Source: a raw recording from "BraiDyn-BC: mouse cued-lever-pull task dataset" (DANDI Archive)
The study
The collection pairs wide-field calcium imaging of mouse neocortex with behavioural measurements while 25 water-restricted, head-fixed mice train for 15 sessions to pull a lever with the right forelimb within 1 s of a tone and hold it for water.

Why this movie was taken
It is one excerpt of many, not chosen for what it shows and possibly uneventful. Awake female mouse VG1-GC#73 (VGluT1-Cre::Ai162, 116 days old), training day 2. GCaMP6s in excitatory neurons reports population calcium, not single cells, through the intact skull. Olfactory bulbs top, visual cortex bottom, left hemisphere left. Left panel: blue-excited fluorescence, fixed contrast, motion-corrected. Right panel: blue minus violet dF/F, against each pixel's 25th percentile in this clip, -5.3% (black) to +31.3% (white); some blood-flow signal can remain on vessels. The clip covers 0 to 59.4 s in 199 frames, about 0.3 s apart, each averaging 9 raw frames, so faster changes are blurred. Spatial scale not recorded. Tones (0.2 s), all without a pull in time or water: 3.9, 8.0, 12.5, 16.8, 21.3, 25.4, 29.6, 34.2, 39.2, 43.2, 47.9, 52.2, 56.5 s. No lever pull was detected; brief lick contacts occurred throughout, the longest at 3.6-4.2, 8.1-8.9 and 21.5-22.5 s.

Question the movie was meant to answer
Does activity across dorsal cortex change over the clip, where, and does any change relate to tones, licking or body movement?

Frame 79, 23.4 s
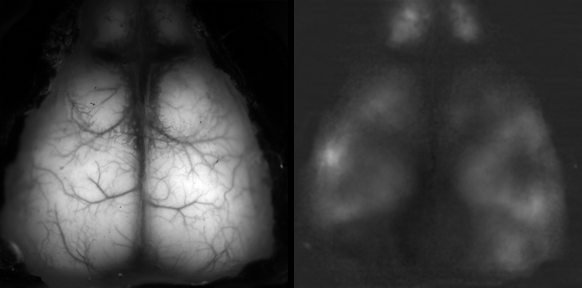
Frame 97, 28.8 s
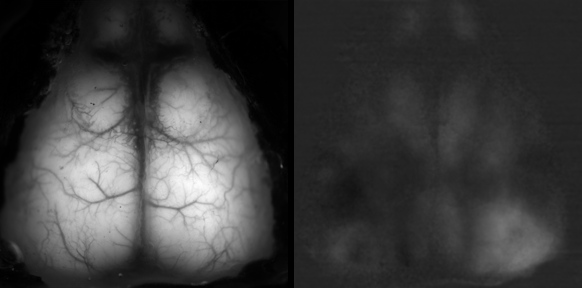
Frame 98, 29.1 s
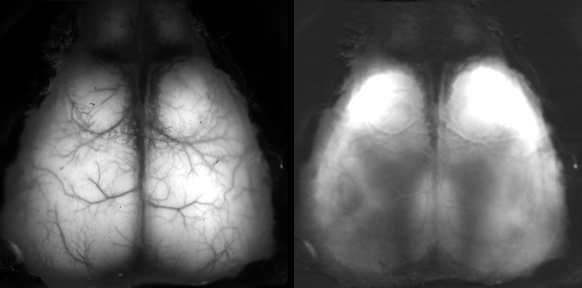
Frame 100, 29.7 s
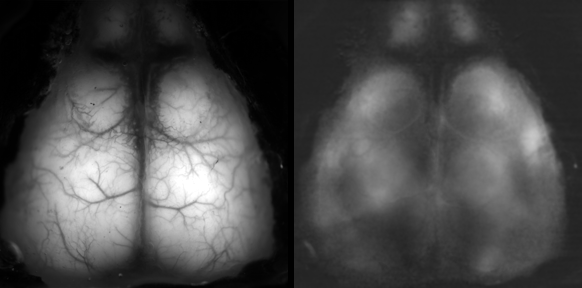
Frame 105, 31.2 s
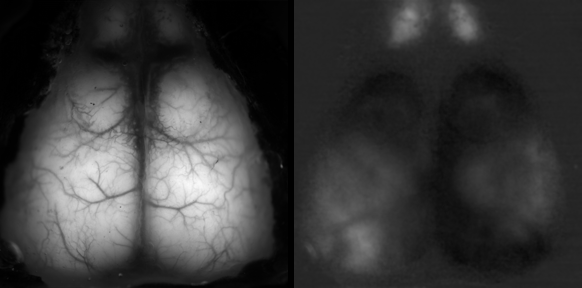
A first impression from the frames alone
A single outsized bilateral frontal discharge within one time step. Seen: excitatory calcium is near baseline at 28.8 s. At 29.1 s it exceeds the display limit on both sides, somewhat more extensively on the right. By 29.7 s it has largely decayed, leaving a right lateral focus. Presumed limb cortex and the olfactory bulbs are relatively spared. From my notes: the step comes 0.5 s before a tone and 0.6 s before a lick contact, and coincides with the largest residual image shift. Inference: a brisk movement or lick initiation recruiting frontal motor cortex is likeliest, because smaller frontal rises at 33.9, 38.4, 42.0 and 55.8 s share part of its territory. An interictal-like event remains possible because of the size and one-step onset, but the event does not recur at full size in this minute.

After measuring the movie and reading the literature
One outsized two-sided frontal cortex burst
In one minute of recording from a fairly quiet mouse, the front of both brain hemispheres flashed once about twice as strongly as at any other time; what set it off is unknown, and a tiny image shift that looked like a body jerk is better explained by the image-alignment step reacting to the flash.

Not testable here: the 30 Hz frames, violet trace, videos, field potential and the rest of the session. The cause is therefore open.

The burst itself is real. At 29.1 s excitatory calcium in frontolateral cortex of both hemispheres rose in one 0.3 s step from about 2% to 31% on the left and 37% on the right. Among 38 fast frontal peaks in six one-minute movies it is the only one above 23 in prominence, at 36. Lateral and retrosplenial cortex joined more weakly, limb cortex was relatively spared, the olfactory bulbs rose over the next 1.5 s, and frontal cortex dipped below baseline for about two seconds. Averaging nine raw frames cannot create such a step, but hides its true width and onset.

It is not a displacement artefact. Shifting the frame back, in the direction that removes vessel residue, leaves 32% and 38%, and a frame with nearly the same displacement shows no frontal rise.

The reader's favoured cause, a brisk movement, loses much of its support. In six of six movies the vertical shift follows where the cortex is bright (r -0.71 to -0.94), in the direction opposite to real displacement. A fit without this event predicts 0.203 px; 0.228 px was observed. The authors aligned blue frames to the mean blue image, so activity probably biased alignment. That is inference: the horizontal relation is weak, and their displacement vectors were unavailable. Load was 0.9, second highest in a quiet clip, but did not track frontal activity.

Licking is only a lead. Mean frontal activity is raised around contacts without this event (p=0.003). Yet this burst came 0.3-0.6 s before its contact, earlier than the average, and only four of eight fast frontal peaks lie within 0.7 s of a contact, close to chance.

I take the burst as the extreme of a graded family (about 55%): a smaller burst at 38.4 s has the same map (r 0.85), and fast peaks of 12-23 occur in this mouse and two of three others. The gap between 23 and 36 counts against this.

An isolated interictal-like discharge is possible (about 25%). Steinmetz et al. described brief, bilateral, anterolateral flashes in GCaMP6 mice, but recurring at about 0.1-0.5 Hz as a distinct cluster. Here there is one in this minute and none in two others of the same mouse. The source paper says its animals showed no aberrant short, large activity, citing Fig. S2, which I could not view. One event does not contradict that, but marks a specific place to check.

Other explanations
1. Isolated interictal-like event (about 25%). For: bilateral, anterolateral, about 2x the next peak, one-step rise, undershoot; form and map match published events. Against: 1 event in 60 s and 0 in two other minutes of this mouse, versus about 0.1-0.5 Hz published; no separate cluster; authors report none. Decisive test, a field potential, not available.
2. Brisk body jerk as trigger (about 15%). For: bin load 0.9, second highest in a quiet clip; a small shift is present. Against: vertical shift follows the brightness centroid, r -0.71 to -0.94 in 6 of 6 movies; a fit without frames 96-102 predicts 0.203 px, observed 0.228. Real displacement would move centroid and image the same way; the relation is opposite. Frontal bursts and V1 bursts shift the picture in opposite directions. Against the bias reading: the horizontal relation is weak (r 0.02 to -0.65), shift steps relate weakly to activity steps (main rho 0.15, p 0.04; not significant in four of the five movies tested except day 14, rho 0.17, p 0.02), and the authors' displacement vectors were not available.
3. Motion, illumination or blood-flow artefact (under 3%): checks.
4. Tone response: the onset frame (29.1-29.4 s, if stamped at its start) ends before the 29.6 s tone. The tone average was p=0.033 with the event, 0.208 without; anticipation not separable.

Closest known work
Nearest: PMC5604087 (Steinmetz 2017, opened by passages). Same: brief, large, bilateral anterolateral wide-field flashes in GCaMP6 mice, including 1 of 5 Slc17a7-Cre;Camk2a-tTA;Ai93 mice, without obvious behaviour. Different: recurrent at about 0.1-0.5 Hz, distinct prominence-width cluster, confirmed electrically; genotypes in the passages I read do not include Ai162. Left as new: only a single event of this look in one VGluT1-Cre::Ai162 mouse, nature unproven.
PMC12307678 (source, opened): states no such events.
PMC10255067 (opened by passages): ALM neurons carry information about spontaneous licks from about 0.2-0.3 s before contact; spikes, not wide-field.
PMC13326863 (opened by passages): spontaneous whisks accompany whole-body twitches; auditory cortex recordings.
PMC6510533 (abstract only): ongoing cortical fluctuations are largely bilateral.
Daigle 2018 (Ai162 line): not opened.

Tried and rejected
Size explained by displacement: rejected. My first draft quoted 30.5/36.0% after shift correction; that was the wrong direction, and the right one gives 32.0/37.8%.
Shift as evidence of a jerk: weakened, not disproved. Six separate patches agree on a vertical shift of 0.21-0.25 px.
Flash or saturation: dark background rises by about 4-7 raw units, and a bright non-cortical speck by about 7%, consistent with stray light but not proof.
Lick link: significant in the average, not supported peak by peak. Movement correlation: none significant.
Very large day-14 values were mainly midline signal, not frontal.
Averaging and excerpting: averaging 9 raw frames blunts a brief event and cannot create it, but hides its true width and onset; a one-minute excerpt cannot give a rate; the clip-based baseline sets the percent scale but not the step. Wide-field signal mixes depths and neighbouring areas by scatter, so borders are approximate. ROIs were placed by eye; the three other mice were not registered to this one.

